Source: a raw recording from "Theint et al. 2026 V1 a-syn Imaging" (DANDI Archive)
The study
Thy1-jRGECO1a mice were injected in primary visual cortex (V1) with alpha-synuclein pre-formed fibrils, which seed aggregates like those of Lewy body dementias, or a control solution, then imaged awake through a cranial window over the following months. It asks how this pathology affects spontaneous and visually evoked activity.

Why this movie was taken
It is one of many recordings in the collection, not chosen for what it shows. Upper-layer V1 of an awake, head-fixed mouse; injection type and time point are not stated. jRGECO1a, a red calcium indicator, brightens when neurons and their processes fire; aggregates are not reported. By protocol, gratings drifting in one of 8 directions were shown to the opposite eye for 1 s with 3 s of gray between; onsets and directions are not in the file. Left: fluorescence, fixed contrast. Right: dF/F of the same field, 0% black to +71% white, against each pixel's 30th percentile; faint flickering grain is photon noise. Excerpt of 59.6 s, 150 frames, each averaging 4 raw frames (10 Hz), so about 0.4 s apart; 1.1 µm per pixel. Frames were rigidly aligned, trimmed and smoothed; depth motion remains, bleaching is uncorrected.

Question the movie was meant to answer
Which cells or processes, if any, change in calcium signal during grating viewing, when, where and how strongly?

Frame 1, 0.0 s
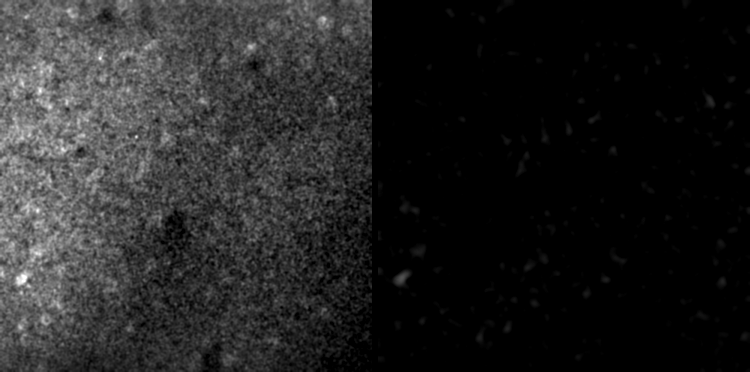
This field of upper-layer visual cortex is mostly quiet as the excerpt opens, with one cell clearly above its own baseline. Thy1 drives jRGECO1a mainly in excitatory pyramidal neurons (PMC6181368). When they spike, calcium enters through voltage-gated channels and the indicator brightens, then fades within a fraction of a second once spiking stops, as calcium is pumped out and unbinds. A few somata, some ring-like because the indicator is largely kept out of the nucleus, stand out from a diffuse neuropil of dendrites and axons. The dark round gaps are probably blood vessels, which lack indicator.

In mouse V1, neurons preferring different directions are known to be intermingled, so each grating should recruit a scattered subset, while locomotion and arousal can alter activity more broadly. Injected fibrils can template misfolding of the neurons' own alpha-synuclein, a largely presynaptic protein, and so could disturb this signalling; neither the injection type nor any aggregate can be read here.

The active cell, soma-sized and in the brighter tissue, shows a dF/F of about 23%, consistent with recent spiking, while the field as a whole sits about 6% below its usual baseline. Fainter patches nearby may be weakly active cells or processes, but many specks are within noise. Without stimulus times, this activity could be evoked or spontaneous.

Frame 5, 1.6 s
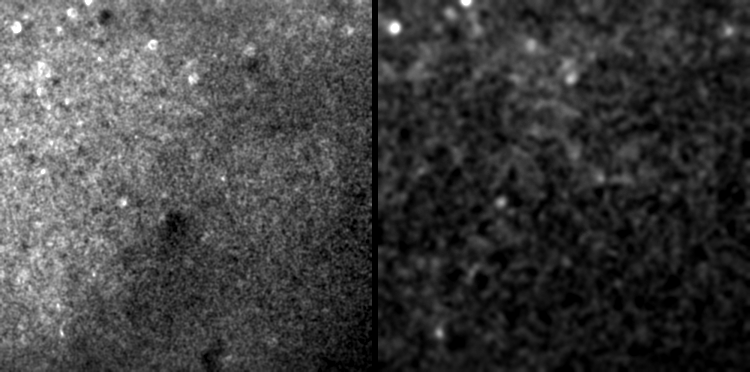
The population moves from near-silence to broad activity, probably as many neurons and their processes fire together. The previously active cell is back at baseline by 0.4 s, when the field average is about 9% below its usual level. From 0.8 s a diffuse signal rises, reaching about 10% above baseline by 1.6 s, strongest in one half of the field (12 to 14% against 5 to 6%). Against it, scattered soma-sized spots appear: one is moderate at 1.2 s and reaches the 71% display limit at 1.6 s, as expected for a burst of spikes, while others reach perhaps 50 to 60%.

A grating onset or a rise in arousal or running could drive this. A pair of spots beside the large dark gap fades between 1.2 and 1.6 s, which calcium clearance alone allows: in Thy1-jRGECO1a mice the V1 signal halves within 0.11 to 0.18 s after its last peak (PMC6181368). A small dark gap also blurs at 1.6 s, so a slight tissue displacement is possible, but the other gaps keep their contrast, which argues against a large shift in depth as the source of the recruitment.

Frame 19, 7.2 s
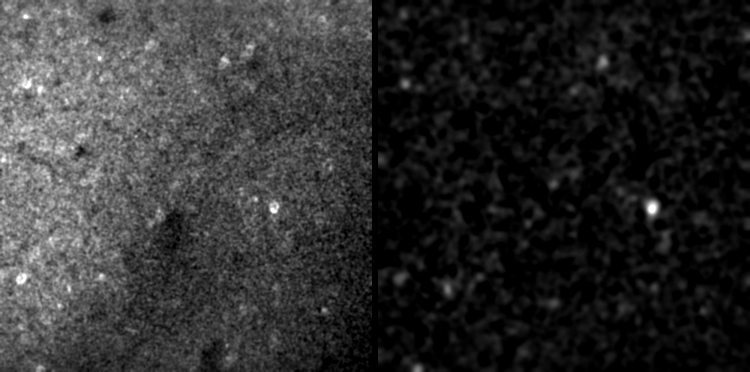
Activity drops to sparse firing, rises broadly once more, and becomes sparse again, with different cells dominating at different moments. The diffuse neuropil signal is down to about 2% by 2.4 s. One soma reaches the display limit at 2.8 s and a different one at 4.8 to 5.2 s, probably after spike bursts; the second then fades in steps through 5.6 and 6.0 s as calcium clears.

From 5.6 to 6.4 s the neuropil is up by 8 to 9% across the field and many scattered somata brighten above it. One of them, at the display limit at 6.0 s, is the same cell that dominated at 1.6 s, so it has fired in both broad rises. The second rise begins 4 s after the first peaked, the spacing of the grating cycle, although two events cannot establish a rhythm.

The rise has gone by 7.2 s, when a ring-shaped soma that first brightened at 6.8 s is at the display limit. Such turnover would suit neurons tuned to different directions, but also spontaneous firing.

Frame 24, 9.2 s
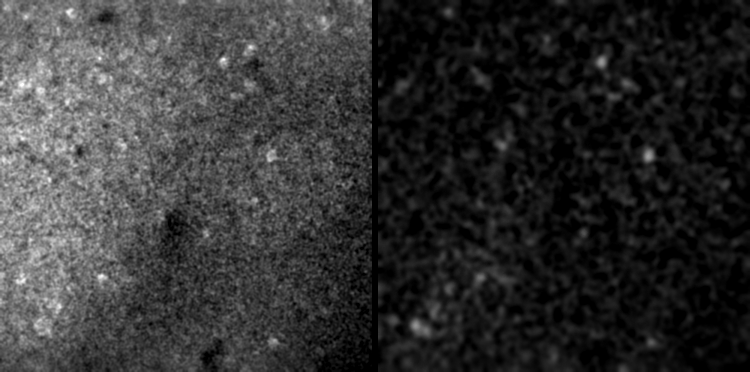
A small, scattered group of neurons fires for about a second, then the field falls quiet. By 7.6 s a close neighbour has joined the ring-shaped soma, and several cells in the brighter tissue and one beside a dark gap also rise. Most of the brighter-tissue cells fade by 8.0 to 8.4 s, while the neighbouring pair stays strong through 8.4 s. Between 7.6 and 8.0 s the neighbour brightens as the ring-shaped soma dims slightly. Depth motion would not easily produce such opposite changes in adjacent cells, so their activity is probably real spiking. The duration would suit a 1 s grating, but spontaneous firing fits too.

By 8.8 s the pair falls to roughly 25 to 40% dF/F, about what this fast indicator should show 0.4 s after spiking stops, so no change of focal plane is needed. At 9.2 s a few different somata are modestly raised, at about 45%, possibly starting to fire.

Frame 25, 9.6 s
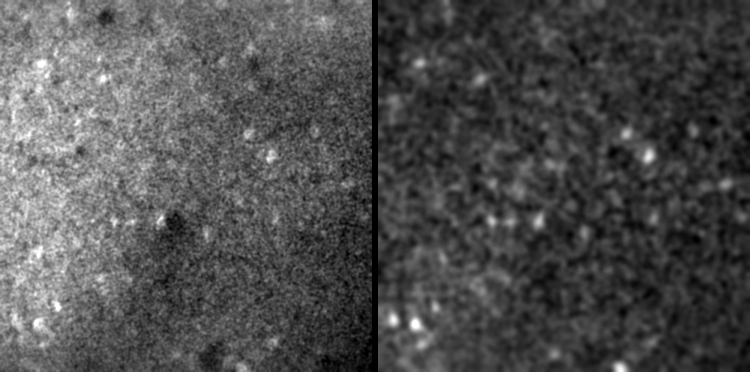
The population swings back to broad activity within 0.4 s: the field average jumps from about 4 to 16% above baseline, the largest diffuse rise so far, and scattered somata brighten above it. The step is present in every part of the field, as expected if dendrites and axons carry widespread input. Two neighbouring cells in the brighter tissue come close to or reach the display limit. One of them was already moderately raised at 9.2 s, so spiking probably continued or strengthened there. A soma across the large dark gap, already active, climbs to about 70% and gains a bright neighbour, while small spots appear beside the gap.

A cluster of somata near a small dark gap becomes hard to see, but the raised neuropil around it lowers its contrast, and the indicator-free gaps keep most of theirs. A slight displacement is possible without explaining the rise. Coming 4 s after the rise that began at 5.6 s and 8 s after the one at 1.6 s, it fits a grating cycle, though movement with arousal remains possible.

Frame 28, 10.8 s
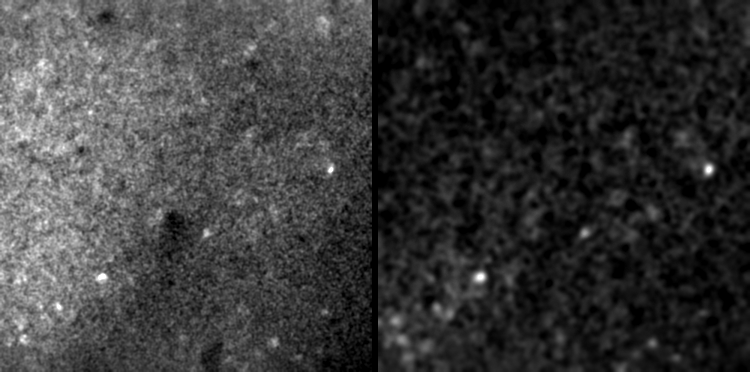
The population falls back from broad to sparse activity over about 1.2 s, and two individual neurons then fire strongly. The diffuse signal declines in steps, from 16% to about 11, 9 and 7%, and the stronger of the two cells in the brighter tissue drops from about 84 to 50% by 10.0 s. The pair across the large gap again separates: one soma climbs from about 55 to 78% while its neighbour falls from 70 to 42%, which favours real spiking over a shared focus change. Both are lower by 10.4 s, at a pace that calcium clearance can account for.

At 10.8 s, two widely separated somata reach or approach the display limit, probably after spike bursts. One was scarcely visible at 10.4 s, the other only faintly. The dark gaps stay recognisable and the neuropil keeps falling, so these look like individual cells rather than broad recruitment.

The diffuse rises at 1.6, 5.6 and 9.6 s are 4 s apart, the period of the grating protocol, which begins to suggest stimulus locking.

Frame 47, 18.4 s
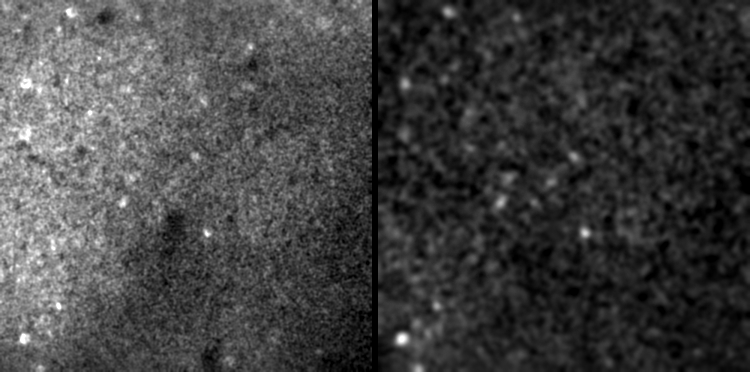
The network alternates between sparse firing and two more broad rises. A soma in the brighter tissue holds the display limit from 11.2 to 12.0 s, suggesting repeated spiking, and is near baseline by 13.2 s. At 13.6 s the neuropil rises by about 9% with a scatter of somata, including one at the edge of the large dark gap that also brightened at 9.6 s. The field is quiet again by 14.8 s, and small, different groups rise weakly around 16 s.

A stronger broad rise, 11 to 13%, runs from 17.6 to 18.4 s. One soma near the large gap and then a second, farther cell reach the display limit, probably after spike bursts, and the cell that dominated at 1.6 and 6.0 s fires again. By 18.4 s these are fading, while a near neighbour of the 12.0 s cell and a soma across the large gap have become strong.

Rises near 1.6, 5.6, 9.6, 13.6 and 17.6 s now form a regular 4 s series, while the leading cells differ between rises. That is what gratings of changing direction would produce, although no onset is recorded.

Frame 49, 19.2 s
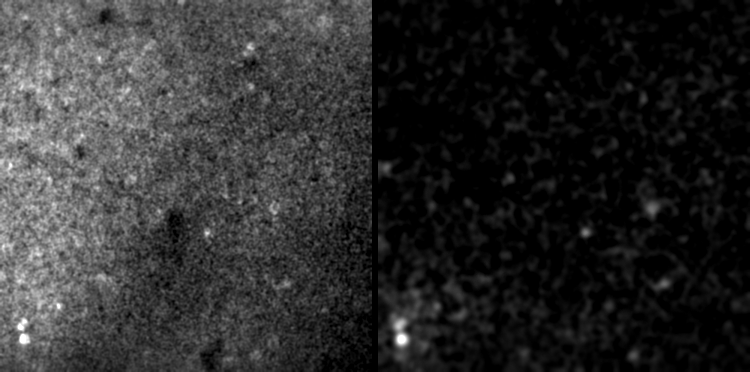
Activity narrows to a local hotspot as the rest of the population falls silent. The strongest soma stays at the display limit throughout, probably with continuing or repeated spiking. An adjacent cell, moderate at 18.8 s, rises further by 19.2 s. The tissue around them is up by about 19% at 18.8 s and 9% at 19.2 s, while the opposite part of the field drops from about 6% to its baseline. This could be local dendrites and axons firing, but light from the bright somata contributes.

Elsewhere, a soma in the brighter tissue falls from about 65 to 25% within 0.4 s and other weak cells fade with it. Thy1-jRGECO1a halves within 0.2 s in V1 (PMC6181368), so the end of spiking is enough to explain this. The hotspot outlasts the broad rise by more than a second, so it is probably local activity rather than part of the shared response.

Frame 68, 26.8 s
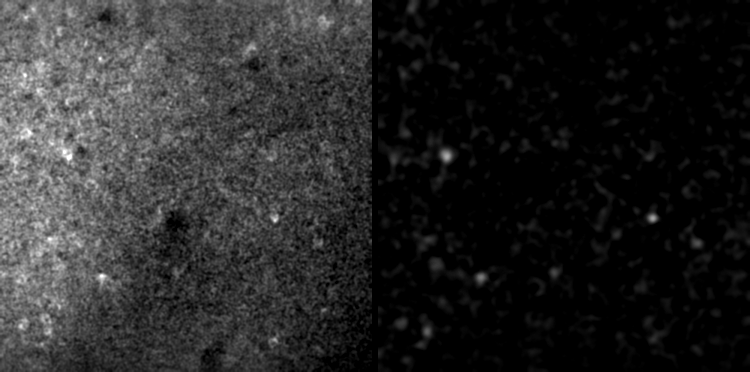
The network alternates between sparse firing and two broad rises. The hotspot pair is near baseline by 20.4 s, when few cells remain active. Neuropil rises by about 7% at 21.6 s, with one strong soma away from the brighter tissue. At 23.2 s the field is about 4% below baseline, yet the soma across the large gap is strong and stays so at 24.4 s, probably through renewed spiking; its activity spans the interval between rises and so does not follow them.

At 25.6 s neuropil rises again by about 7% as two neighbouring somata brighten, one far beyond the display limit, with another soma at the large gap's edge. All three also brightened in the 9.6 to 10.0 s rise, exactly four cycles earlier. All are quiet by 26.8 s, when a cell beside a small gap leads a modest new set.

These rises extend the 4 s series that began at 1.6 s. Return of the same cells after 16 s would fit neurons tuned to a grating orientation if directions are shown in a fixed order.

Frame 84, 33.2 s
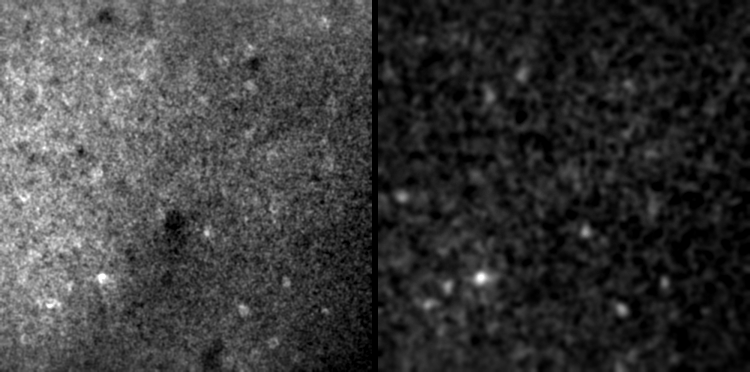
The population falls nearly silent, passes through a weak rise, then starts to return to broad activity. The cell beside the small gap is back near baseline by 28.0 s, while a soma in the brighter tissue stays moderately raised and a cell beside the large gap joins it. All are quiet by 28.8 s. Neuropil rises by only 3 to 4% at 29.6 to 30.0 s, the weakest of the 4 s series, and the soma at the large gap's edge fires at 30.4 s as the neuropil falls back. Only faint cells follow.

At 33.2 s neuropil is up by about 7%, and the same soma in the brighter tissue that was raised at 28.0 s approaches the display limit with several weaker cells, probably after a spike burst. Small gaps are about as sharp as before, which favours renewed spiking over refocusing.

The 29.6 s rise falls on the 4 s series, and the signal at 33.2 s is still climbing toward the next mark, further support for stimulus locking; the unequal amplitudes suggest some gratings drive this field more than others.

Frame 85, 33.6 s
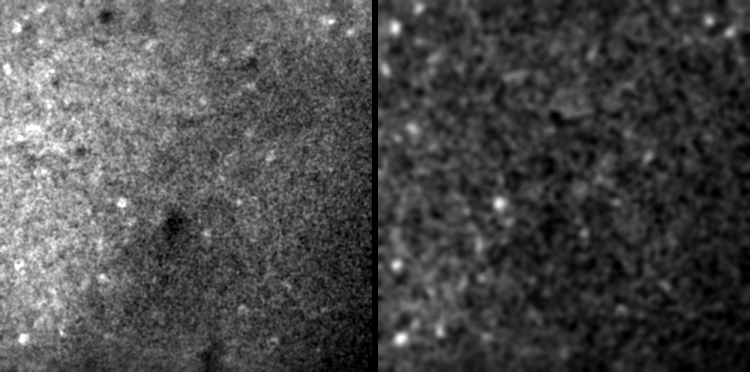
The population swaps much of its active set within 0.4 s while the field average doubles, from about 7 to 15%. A soma in the brighter tissue, close to the large dark gap, jumps from near baseline to the display limit, and several scattered somata toward the field's edges also brighten strongly, as spike bursts would produce. The previous dominant soma drops from about 67 to 43%, a loss that calcium clearance can explain within one 0.4 s step.

The strongest cells are familiar. The gap-side soma and the bright edge cell also led the 17.6 s rise, and those two with several weaker cells were active at 1.6 s, eight grating cycles earlier. Recurrence of one particular set is hard to obtain from a general arousal rise, and points to neurons selective for what that grating shows.

A thin dark streak beside a sharp-edged raised patch suggests a brief displacement of the tissue, but the indicator-free gaps keep their contrast, so it probably adds little to the recruitment. The rise falls exactly on the 4 s series.

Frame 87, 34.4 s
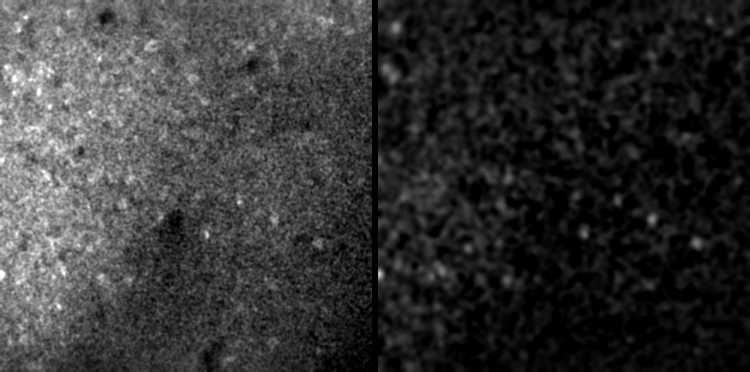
The broad activity decays over 0.8 s, leaving a few weakly active neurons. The field average falls from about 15 to 9 and then 5%, while the soma beside the large dark gap dims from about 74 to 58 and 25%. The bright edge cell holds at the display limit through 34.0 s before dropping to about 42%. That gradual, unequal fading in the same set of cells fits calcium clearing after spikes that stopped at different times, so the recruitment at 33.6 s was probably real. The thin dark streak and raised patch are already gone, so any displacement was brief.

The fading needs no further plane shift. By 34.4 s several scattered somata across the large gap show modest dF/F, up to about 45%, probably weak firing.

The time course, about 1 s from rise to fall, suits a 1 s grating, although a short movement bout could look similar in the neuropil alone.

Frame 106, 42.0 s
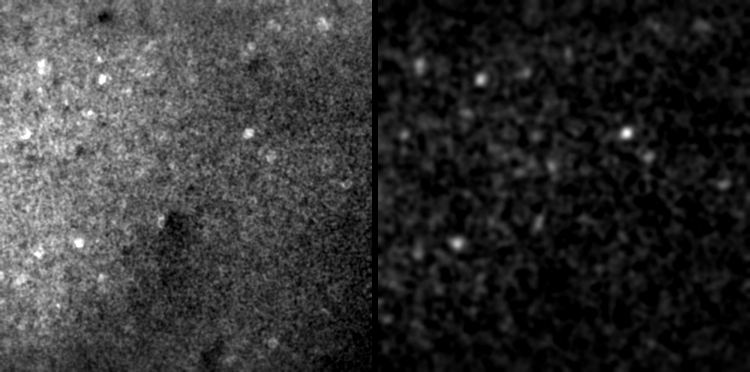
Individual firing gives way to a broad rise, a local burst, and another broad rise. The field is quiet at 36.0 s. By 36.8 s, two somata flanking the large dark gap are strong over a very low neuropil, so they probably spiked individually.

At 37.6 s neuropil is up by 11 to 12% over the whole field, and several somata reach the display limit, including the bright edge cell of 33.6 s. By 38.4 s the shared signal has shrunk to one region: several neighbouring somata in the brighter tissue rise together, with the surrounding tissue up by about 20% against 2% on the opposite side. Shared local input could recruit them, though light from the bright somata contributes. From 39.2 to 40.0 s one other soma is strong, with a weaker one beside it, and both have largely faded by 40.8 s.

At 41.6 s neuropil rises again by about 7%. The soma at the large gap's edge and one of the pair across it brighten, as they did at 9.6 to 10.0 and 25.6 s. Both broad rises fall on the 4 s series, and this return at 16 s intervals strengthens the case for tuned grating responses.

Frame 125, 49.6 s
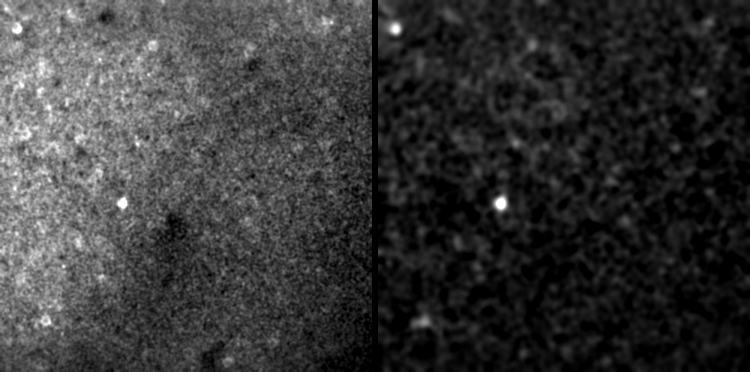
The population alternates between near-silence and scattered firing, ending with two strongly active neurons. The whole field dips about 9% below baseline at 43.6 s and 7 to 8% below at 47.2 s. Everything with indicator dims roughly in proportion while the large gap's indicator-free core changes little, so stray screen light is an unlikely cause; falling neuropil calcium or a blood-volume change could contribute.

One soma jumps to the display limit at 44.0 s, scattered somata follow, and neuropil peaks at about 8% at 45.2 s before a small cluster in the brighter tissue leads at 45.6 s. At least three somata from 44.4 s are raised again at 48.4 s, after one cell in the brighter tissue reaches the limit at 48.0 s.

At 49.6 s two widely separated somata, one near the large gap, reach the display limit from near baseline, over neuropil raised by only 6%. These same two cells led the rises at 17.6 and 33.6 s, so they have returned every 16 s. The diffuse rises here are blunter than before, but this timing of individual cells fits grating-tuned responses well.

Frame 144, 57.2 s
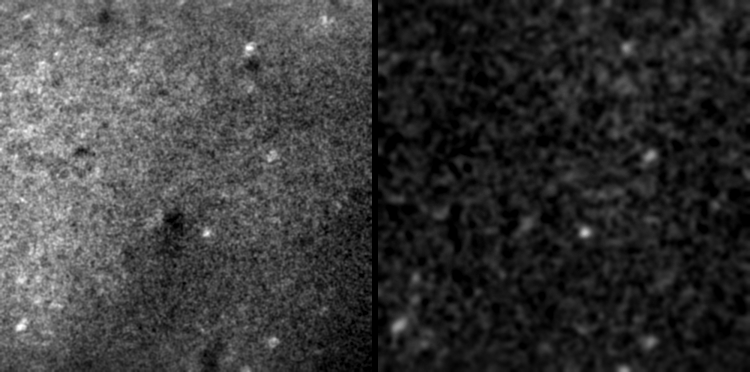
The population moves from scattered firing through a broad rise to a local burst. The two strong neurons of 49.6 s fade to near baseline by 50.8 s, while another soma that also fired strongly at 18.0 s reaches the display limit at 50.4 s. Only a few cells stand out at 52.0 s. At 53.6 to 54.0 s neuropil rises by about 10% with many weak somata, but none dominates. Small gaps remain sharp, so this is probably real dendritic and axonal activity, although stretched spots suggest some tissue motion.

By 54.8 s the field average is back at baseline, with one soma in the brighter tissue near the display limit. At 55.6 s a neighbouring cluster fires and the tissue around it is up by about 22%, against 5% on the opposite side; it is largely lost by 57.2 s. The soma across the large gap rises with it and stays strong as the cluster disappears, so it probably kept spiking.

The 53.6 s rise and the one beginning at 57.2 s fall on or within 0.4 s of the 4 s series, whereas the 55.6 s burst does not, suggesting grating-locked and local spontaneous activity coexist.

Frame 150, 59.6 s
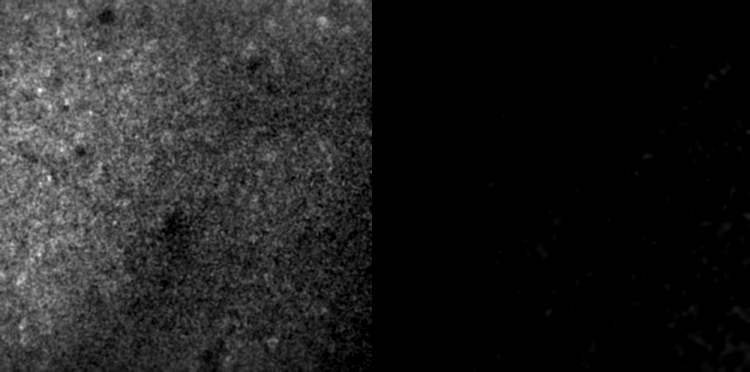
The population makes one more broad rise, a few neurons fire strongly, and then the field goes dark. At 57.2 to 57.6 s neuropil is up by about 7%, a soma already raised at 57.2 s passes the display limit, and a cell at the large dark gap's edge and a cluster in the brighter tissue join it. That soma and the gap-edge cell also fired together at 9.6 and 25.6 s, so a familiar set has returned, 32 s after its last strong appearance. Neuropil has fallen back to about 3% by 58.0 s, when one cluster cell is still at the display limit.

The first strong soma then fades in steps, from about 109 to 66, 24 and 6% between 58.0 and 59.2 s, as calcium clearance after a spike burst would predict. The cluster fades faster, as the whole field sinks to about 9% below baseline and stays there. A similar level was reached at 0.4 and 43.6 s, so this is a recurring trough rather than bleaching; low neuropil calcium, blood volume or a small depth change could each contribute.

The rise falls on the 4 s series that began at 1.6 s, which strongly favours grating-locked activity.

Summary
Upper-layer V1 pyramidal neurons admit calcium when they spike; jRGECO1a brightens, then fades as calcium clears. Here the diffuse neuropil rose about every 4 s throughout the minute, at 1.6, 5.6, 9.6, 13.6, 17.6, 21.6, 25.6, 29.6, 33.6, 37.6, 41.6, 45.2, 49.6 to 50.4, 53.6 and 57.2 to 57.6 s. Peaks ran from about 4% (29.6 s) to 16% (9.6 s) above baseline, and each rise recruited a scattered set of somata, some beyond the 71% display limit. Many of those somata faded within about a second. Between rises, other neurons fired alone, and local bursts appeared in the brighter tissue at 18.8, 38.4 and 55.6 s. The whole field dipped below baseline at 0.4, 22.8 to 23.2, 43.6, 47.2 and 59.2 to 59.6 s. Indicator-free gaps kept similar contrast through the rises, so depth shifts probably explain little of them, although small displacements remain. Injection type and any effect of pathology cannot be read.

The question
Yes, with the cause inferred from timing. Neuropil over the whole field and a subset of somata change on the 4 s period of the grating protocol. On average the field climbs about 9 percentage points from trough to peak and falls within about 1 to 1.5 s. About 26 of 130 active soma-sized spots follow this rhythm, where about 1 would by chance, and 21 of them peak together with the neuropil. A second grating recording from this mouse shows the same 4 s rhythm; two black-screen recordings from it do not. The leading cells also recur: the active set is most alike eight cycles (32 s) apart and somewhat alike four cycles (16 s) apart. For example, one soma near the large gap fired at 17.6, 33.6 and 49.6 s, and one at the gap's edge at 9.6, 25.6, 41.6 and 57.6 s. This suggests neurons tuned to direction or orientation, with eight directions shown in a fixed order. Onsets and directions are not recorded, so latency and preferred direction cannot be given.

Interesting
1. The neuropil follows nearly every cycle while the leading somata change. This could be shared visual input to many processes, with each direction firing its own tuned cells; in other mouse V1 recordings neuropil responses to gratings are also more reliable than somatic ones (PMC5519560). High confidence in the 4 s rhythm and 32 s recurrence, moderate in tuning. Align the full recording to logged onsets and directions, and compare with a shuffled stimulus order.

2. Some activity ignores the rhythm: the soma just across the large gap fired repeatedly between rises (20.0 to 25.2, 36.0 to 38.8, 55.6 to 57.6 s), and neighbouring cells burst together at 18.8, 38.4 and 55.6 s. This could be spontaneous local input, or an effect of running. Moderate confidence that it is not grating-locked, low in the cause. Use running and pupil records with neuropil-corrected traces, then post-mortem staining for phosphorylated alpha-synuclein in those cells.

3. Whole-field troughs of 4 to 10% could reflect withdrawn neuropil activity, blood volume or slight depth motion. Signal dims roughly in proportion to brightness while the large gap's indicator-free core changes little, which argues against screen light; the 30th-percentile baseline also guarantees some values below zero. The troughs are clear, their cause uncertain. Image a calcium-insensitive fluorophore simultaneously.

